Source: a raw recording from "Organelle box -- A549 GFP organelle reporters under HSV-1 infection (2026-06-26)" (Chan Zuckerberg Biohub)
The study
Live A549 human lung adenocarcinoma cells, each well carrying one GFP-tagged organelle marker, are filmed uninfected or with mCherry-tagged herpes simplex virus 1 (HSV-1) at MOI 3. The collection allows markers to be compared between conditions.

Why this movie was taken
It is one of 32 infected fields (wells B5, C5) with GFP-tagged G3BP1, a marker for stress granules; 9 uninfected fields come from well A5. Nobody chose it for what it shows. Four panels of one field: top left, G3BP1-GFP, maximum projection that may not span the cells' whole depth; top right, label-free phase reconstructed from brightfield, one plane; bottom left, virus mCherry, which fills infected cells, one plane; bottom right, Hoechst (DNA), one plane. Spinning-disk confocal, 0.352 µm per pixel. Seven frames at 0, 3, 6, 9, 12, 15 and 18 h after virus was added; cells can move, divide or detach unseen between frames. Fluorescence is reduced in size, with fixed contrast and gamma 0.7; the brightest parts can saturate. Bleaching, drift and focus are not corrected. Fields of one well may overlap and are not independent replicates.

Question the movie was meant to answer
None is stated; it can be used to ask whether G3BP1 distribution, cell shape, viral mCherry or DNA staining change over 18 h after virus addition, and when.

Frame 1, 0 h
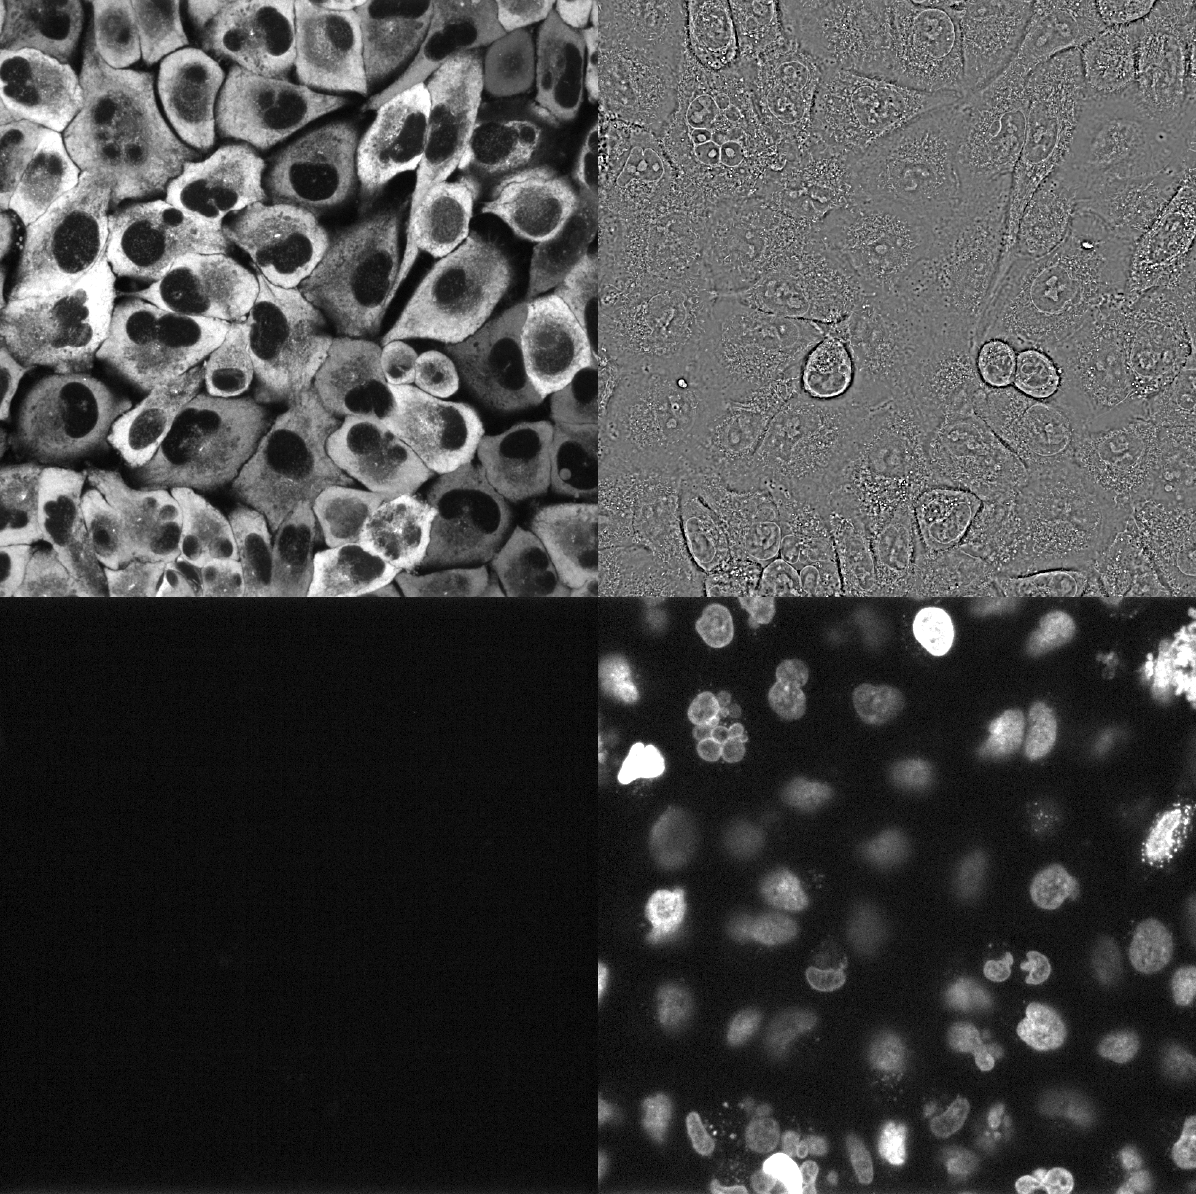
These A549 cells form a nearly confluent epithelial sheet, and each carries GFP-tagged G3BP1, an RNA-binding protein that patrols the cytoplasm. In other work, when stress kinases such as PKR phosphorylate eIF2α and translation stalls, untranslated mRNA is released from ribosomes and G3BP1 condenses with it into stress granules. HSV-1 produces double-stranded RNA that can trigger PKR, but its ICP34.5 and Us11 proteins oppose that response and its vhs nuclease degrades mRNA. The experiment can therefore show whether granules form, or are held off, as infection proceeds.

At the start, G3BP1 is mostly dispersed through the cytoplasm and kept out of the nuclei, as expected of cells that are translating normally. Its level differs between neighbours, probably through unequal expression or cell thickness. A few cells hold small bright specks, and one rough-edged cell has patchy signal, so the baseline is not entirely granule-free. Viral mCherry is undetectable, which fits a virus that has yet to enter and express its genes. Many nuclei are lobed or split into micronuclei, pointing to earlier faulty divisions rather than infection. Two small, rounded, touching cells are probably recent daughters, suggesting that some cells are still cycling.

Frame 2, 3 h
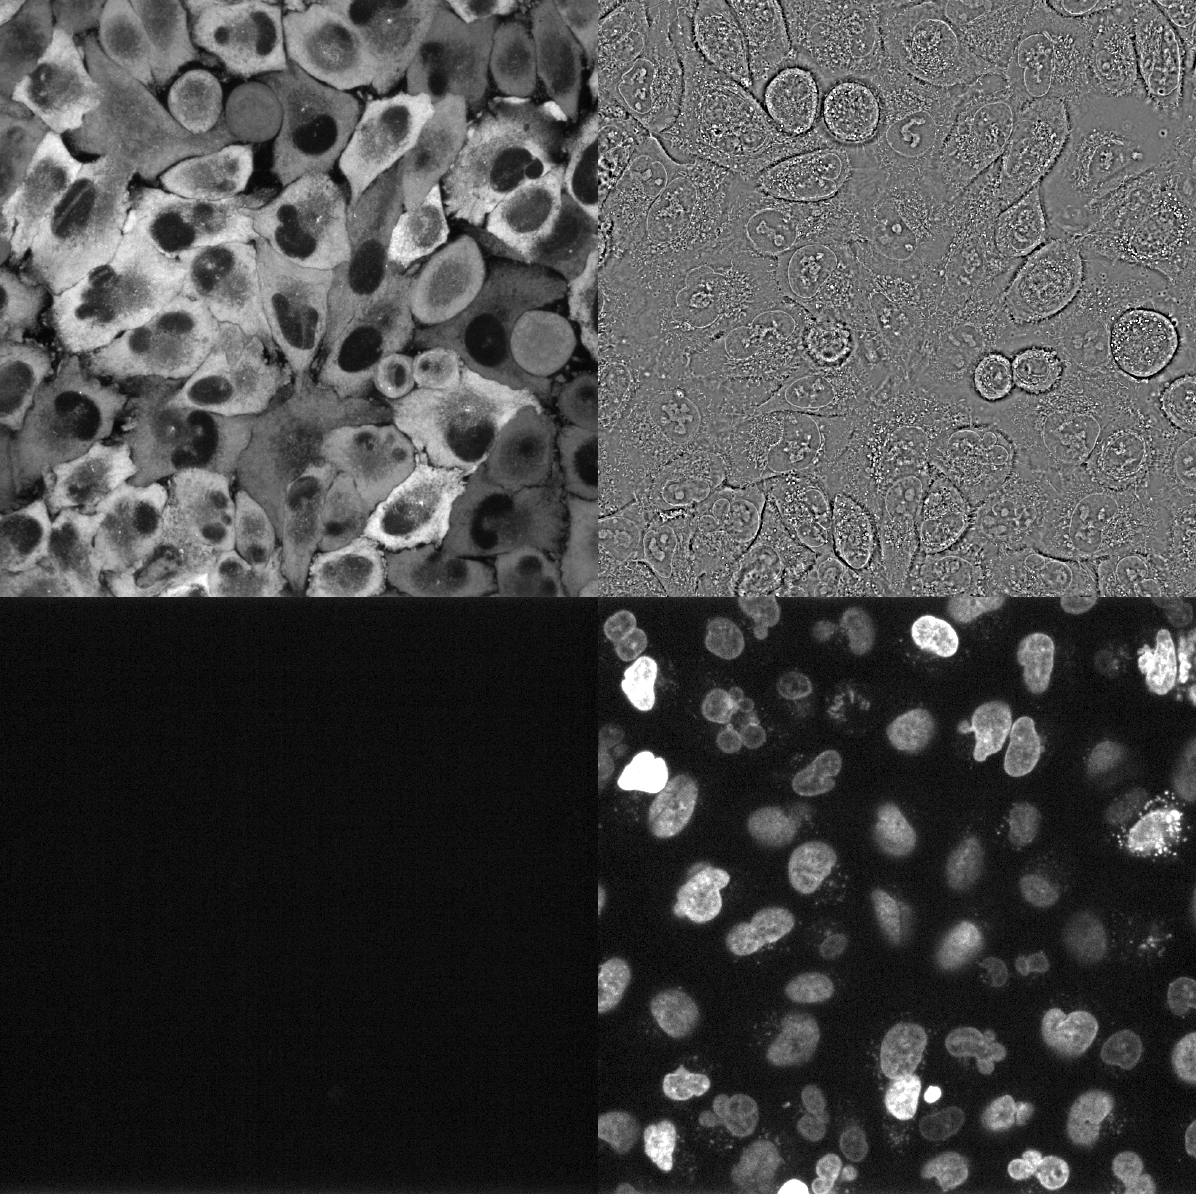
At 3 h the cells show no detectable stress-granule response: G3BP1 remains dispersed in the cytoplasm, with only occasional small specks, and viral mCherry is still absent. In other work HSV-1 expresses its first genes by this time, so virus may already be inside, with reporter still too scarce to see; lack of infection in these cells is not excluded.

The sheet is still active. Neighbours have shifted, and many have more ragged, fringed edges, probably protrusions or retraction fibres, though a changed focal depth could expose them. Two newly rounded cells have G3BP1 spread throughout and Hoechst-stained DNA in scattered clumps, consistent with mitosis after nuclear-envelope breakdown. Early cytopathic rounding is less likely without viral signal.

The touching pair called recent daughters remains small and round; healthy daughters usually reflatten sooner, so these cells may be stalled or dying. The earlier patchy cell, if it is the ragged one now near its place, has regained a more even G3BP1 distribution.

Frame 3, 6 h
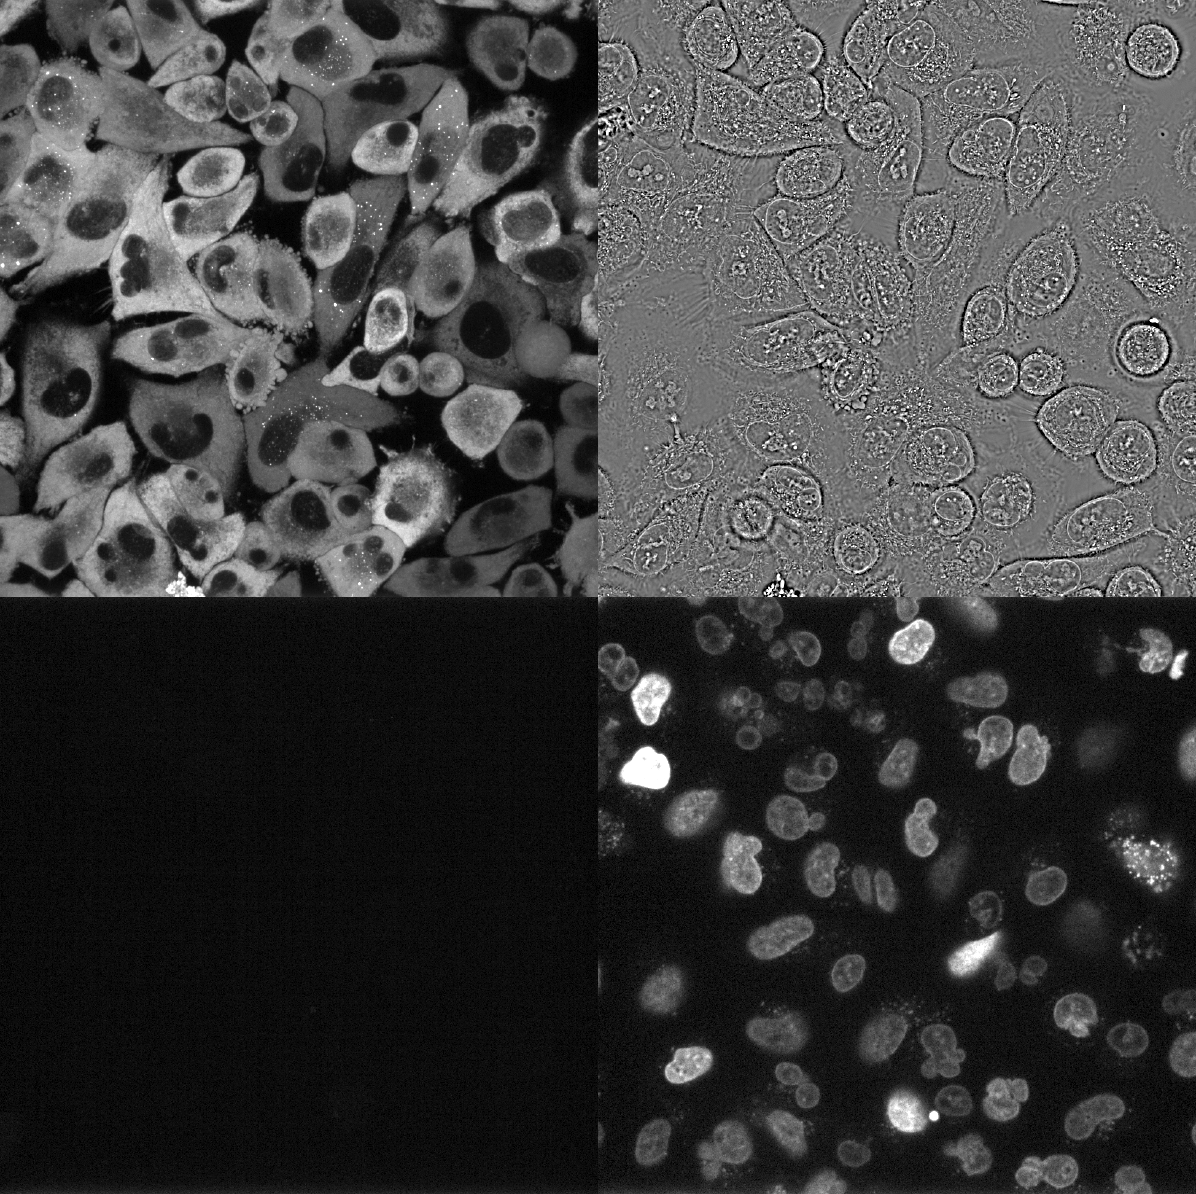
Some cells are now condensing G3BP1 into granules. Several cells that were diffuse at 3 h, including a dim spindle-shaped cell and a broad one near the middle of the sheet, carry many small, round cytoplasmic puncta (about 30 in the broad cell). Their dimness argues against simple overexpression. These are probably stress granules, implying stalled translation, though in A549 cells RNase L activation makes similarly small G3BP1 bodies without PKR (PMC7008361). Most neighbours stay diffuse, so the response is cell-by-cell.

The sheet is also loosening: cells have drawn in and rounded, cutting cell cover from about 97% to 86% of the field, and two neighbours have heavily blebbed margins, suggesting actomyosin contraction and weakened adhesion. Hoechst is also becoming flatter across nuclei, with faint outlines in some, perhaps the first chromatin displacement. Uninfected fields at this time keep spreading, with nuclei still brightest inside and no comparable granule-filled cells, so the changes go with infection. Viral mCherry is barely above background in only two cells; these responses therefore mostly precede detectable reporter.

One of the mitotic cells has apparently exited abnormally, since small cells with several small nuclei now crowd its place. The other remains round with scattered DNA, suggesting prolonged arrest. The touching pair has still not spread, strengthening the case that it is stalled.

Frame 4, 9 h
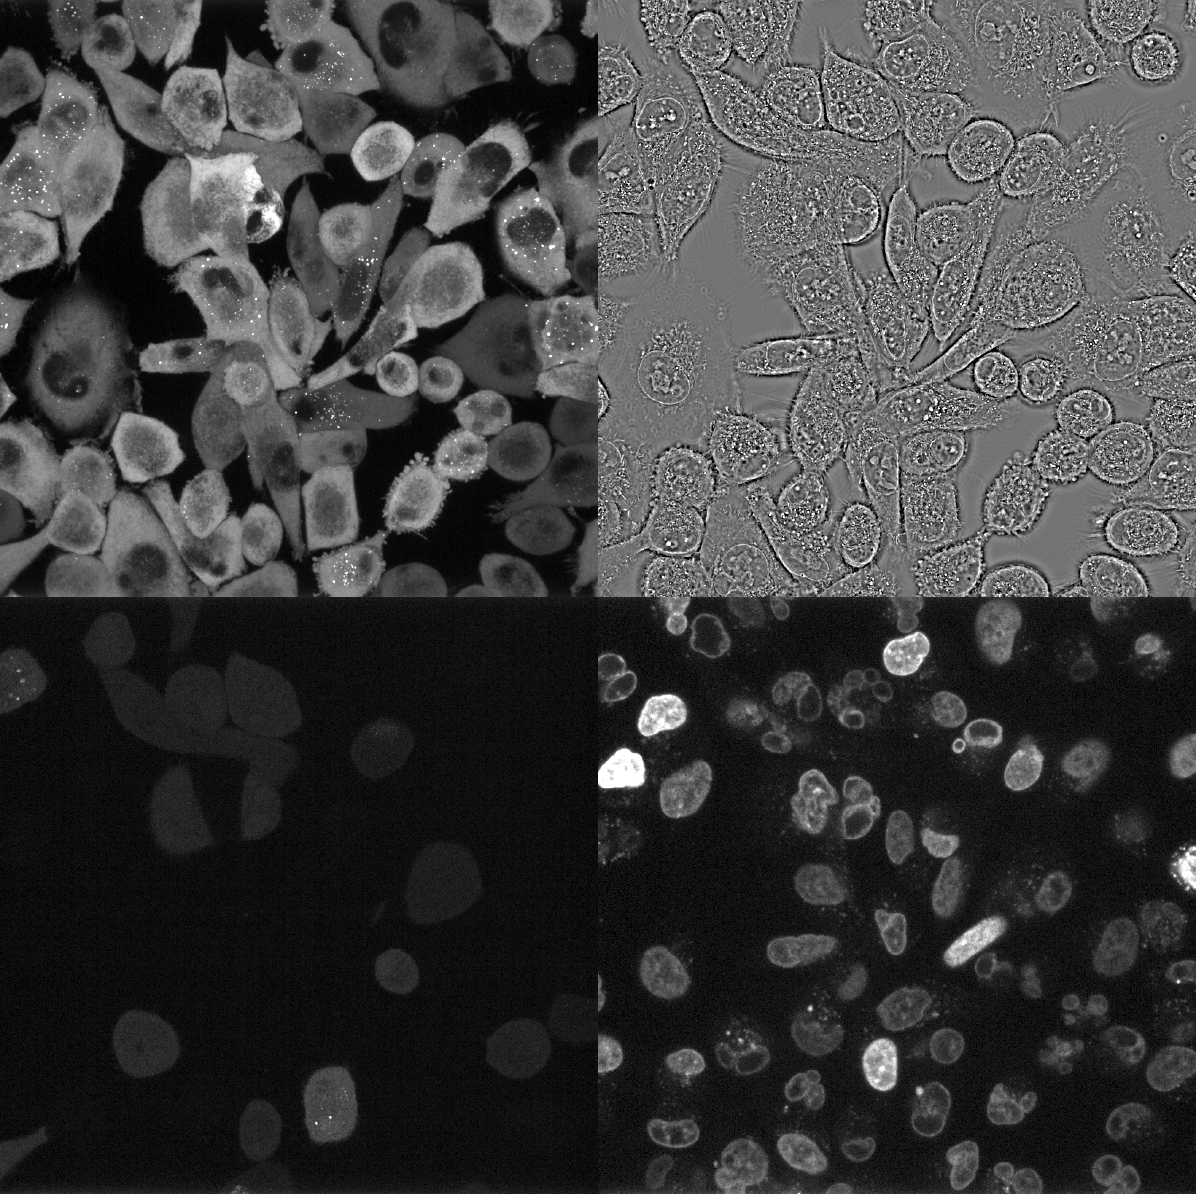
HSV-1 gene expression has become clearly visible: between 6 and 9 h, viral mCherry rises from barely detectable in two cells to dim in a substantial minority, about a fifth of the cell area, with small bright foci in a few. Many of these cells are rounded, smooth-edged and in neighbouring clusters. Several of their nuclei show Hoechst pushed into a rim with a darker interior, probably because viral replication compartments displace host chromatin.

G3BP1 granules and reporter segregate. Nearly all reporter-positive cells keep G3BP1 diffuse, whereas the spindle cell and the broad cell retain their granules and, like other punctate cells, lack mCherry. This fits viral suppression of granules through vhs, ICP34.5 or Us11. Alternatively, granule-bearing cells may be stressed bystanders, or cells whose stalled translation delays reporter production. Blebbing, too, occurs mainly in reporter-negative cells, so it does not simply mark advanced infection.

One of the touching round pair now expresses mCherry, so my suspicion that both were dying looks too strong: that cell is still making protein.

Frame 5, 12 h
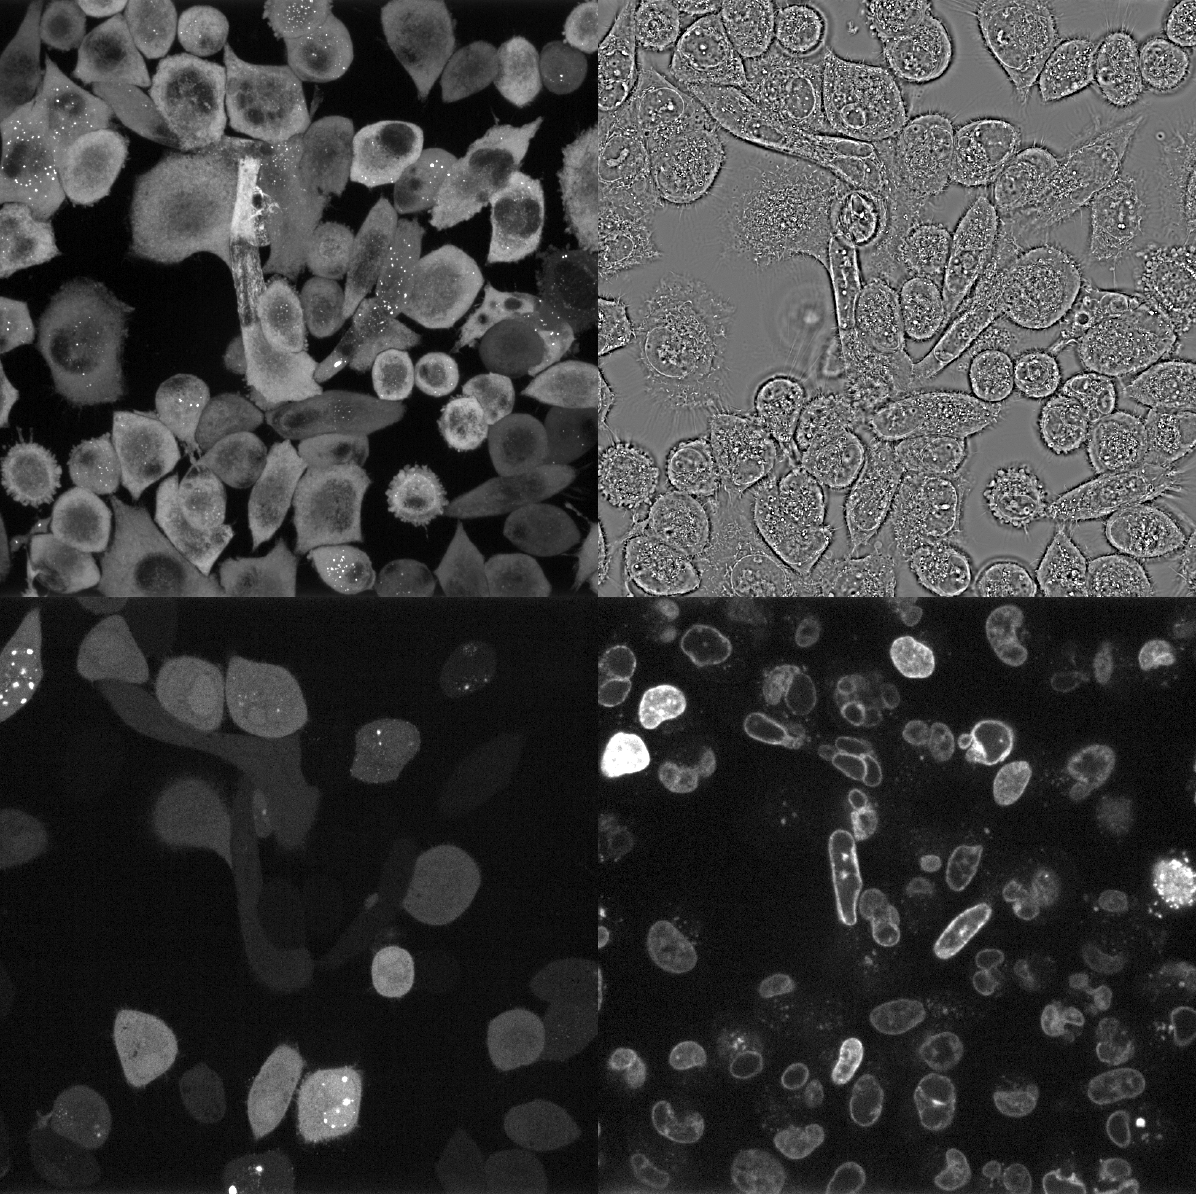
HSV-1 gene expression is accelerating: cells that were dim at 9 h now hold several-fold more mCherry, foci have grown, and further cells have turned faintly positive. These late starters could be slower infections or secondary spread. In several infected cells Hoechst forms a sharper, brighter rim around a dark interior, consistent with expanding replication compartments pushing chromatin outward.

G3BP1 granules are reversible. The broad mid-sheet cell has lost most of its puncta (about 32 to 7), and a cell with a large dark nucleus has almost cleared its coarse ones, both without detectable mCherry. This favours dynamic granules over fixed aggregates; translation may have recovered, or viral antagonists may be acting before the reporter shows. Granules in the spindle cell's place now lie within a faintly mCherry-positive outline that extends into a narrow cell with an intensely Hoechst-stained nucleus. The earlier spindle cell's nucleus was dim, so these granules probably belong to the narrow neighbour, while the smooth spindle beside them may be the original cell, now cleared. Bright reporter cells remain mostly diffuse, but segregation is no longer strict.

The touching pair has diverged: one cell has risen about fivefold to bright, while the other is only just positive.

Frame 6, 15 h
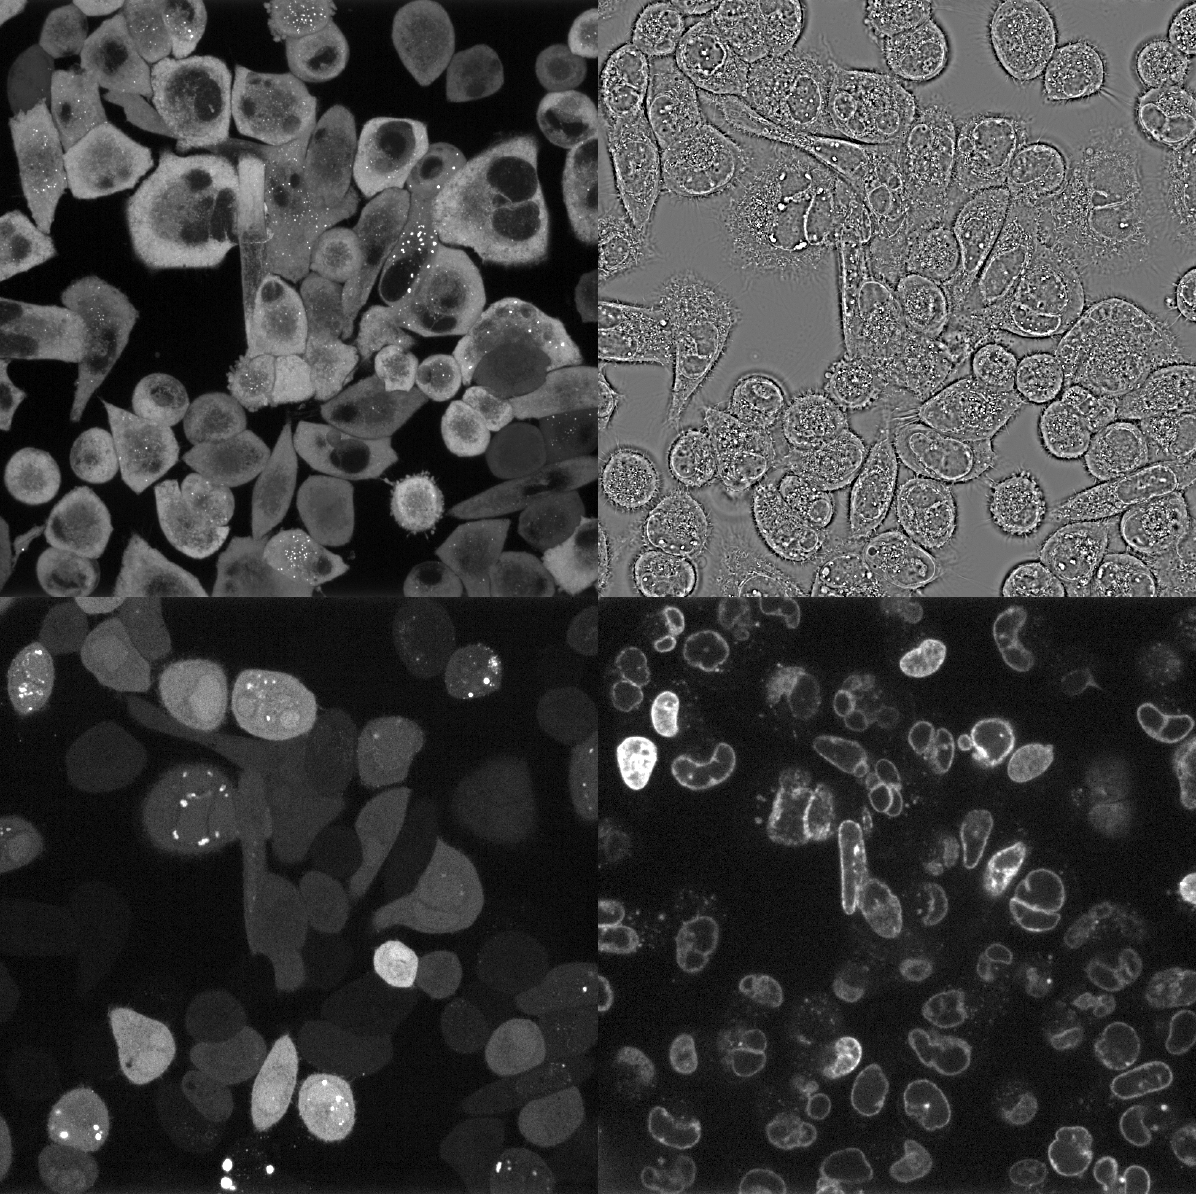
Infection is now reaching most of the population: many cells that lacked mCherry at 12 h are faintly positive, consistent with secondary spread or slow primary infections. The broad cell that had shed its granules is among them. The lagging member of the touching pair has brightened clearly, while its partner is now intensely bright. More nuclei have Hoechst confined to a thin rim, as expected while replication compartments expand.

A large cell near the middle now has several abutting nuclear voids, with bright mCherry deposits along their borders, possibly viral proteins gathering at nuclear margins. To its right, two neighbouring cells seem replaced by one broad cell with two nuclei. Virus-driven fusion is possible in both, but overlap or pre-existing multinucleation is not excluded.

The spindle-shaped cell with the coarsest G3BP1 granules is weakly but clearly mCherry-positive throughout, and its intensely stained nucleus matches the narrow cell of 12 h. It therefore combines granules with low viral expression, while the smooth spindle beside it is several-fold brighter in mCherry and has no coarse granules. Small puncta also occur in other weakly positive cells. Granules thus do not exclude viral expression, but the brightest mCherry cells carry the fewest, as antagonism at high viral expression would predict.

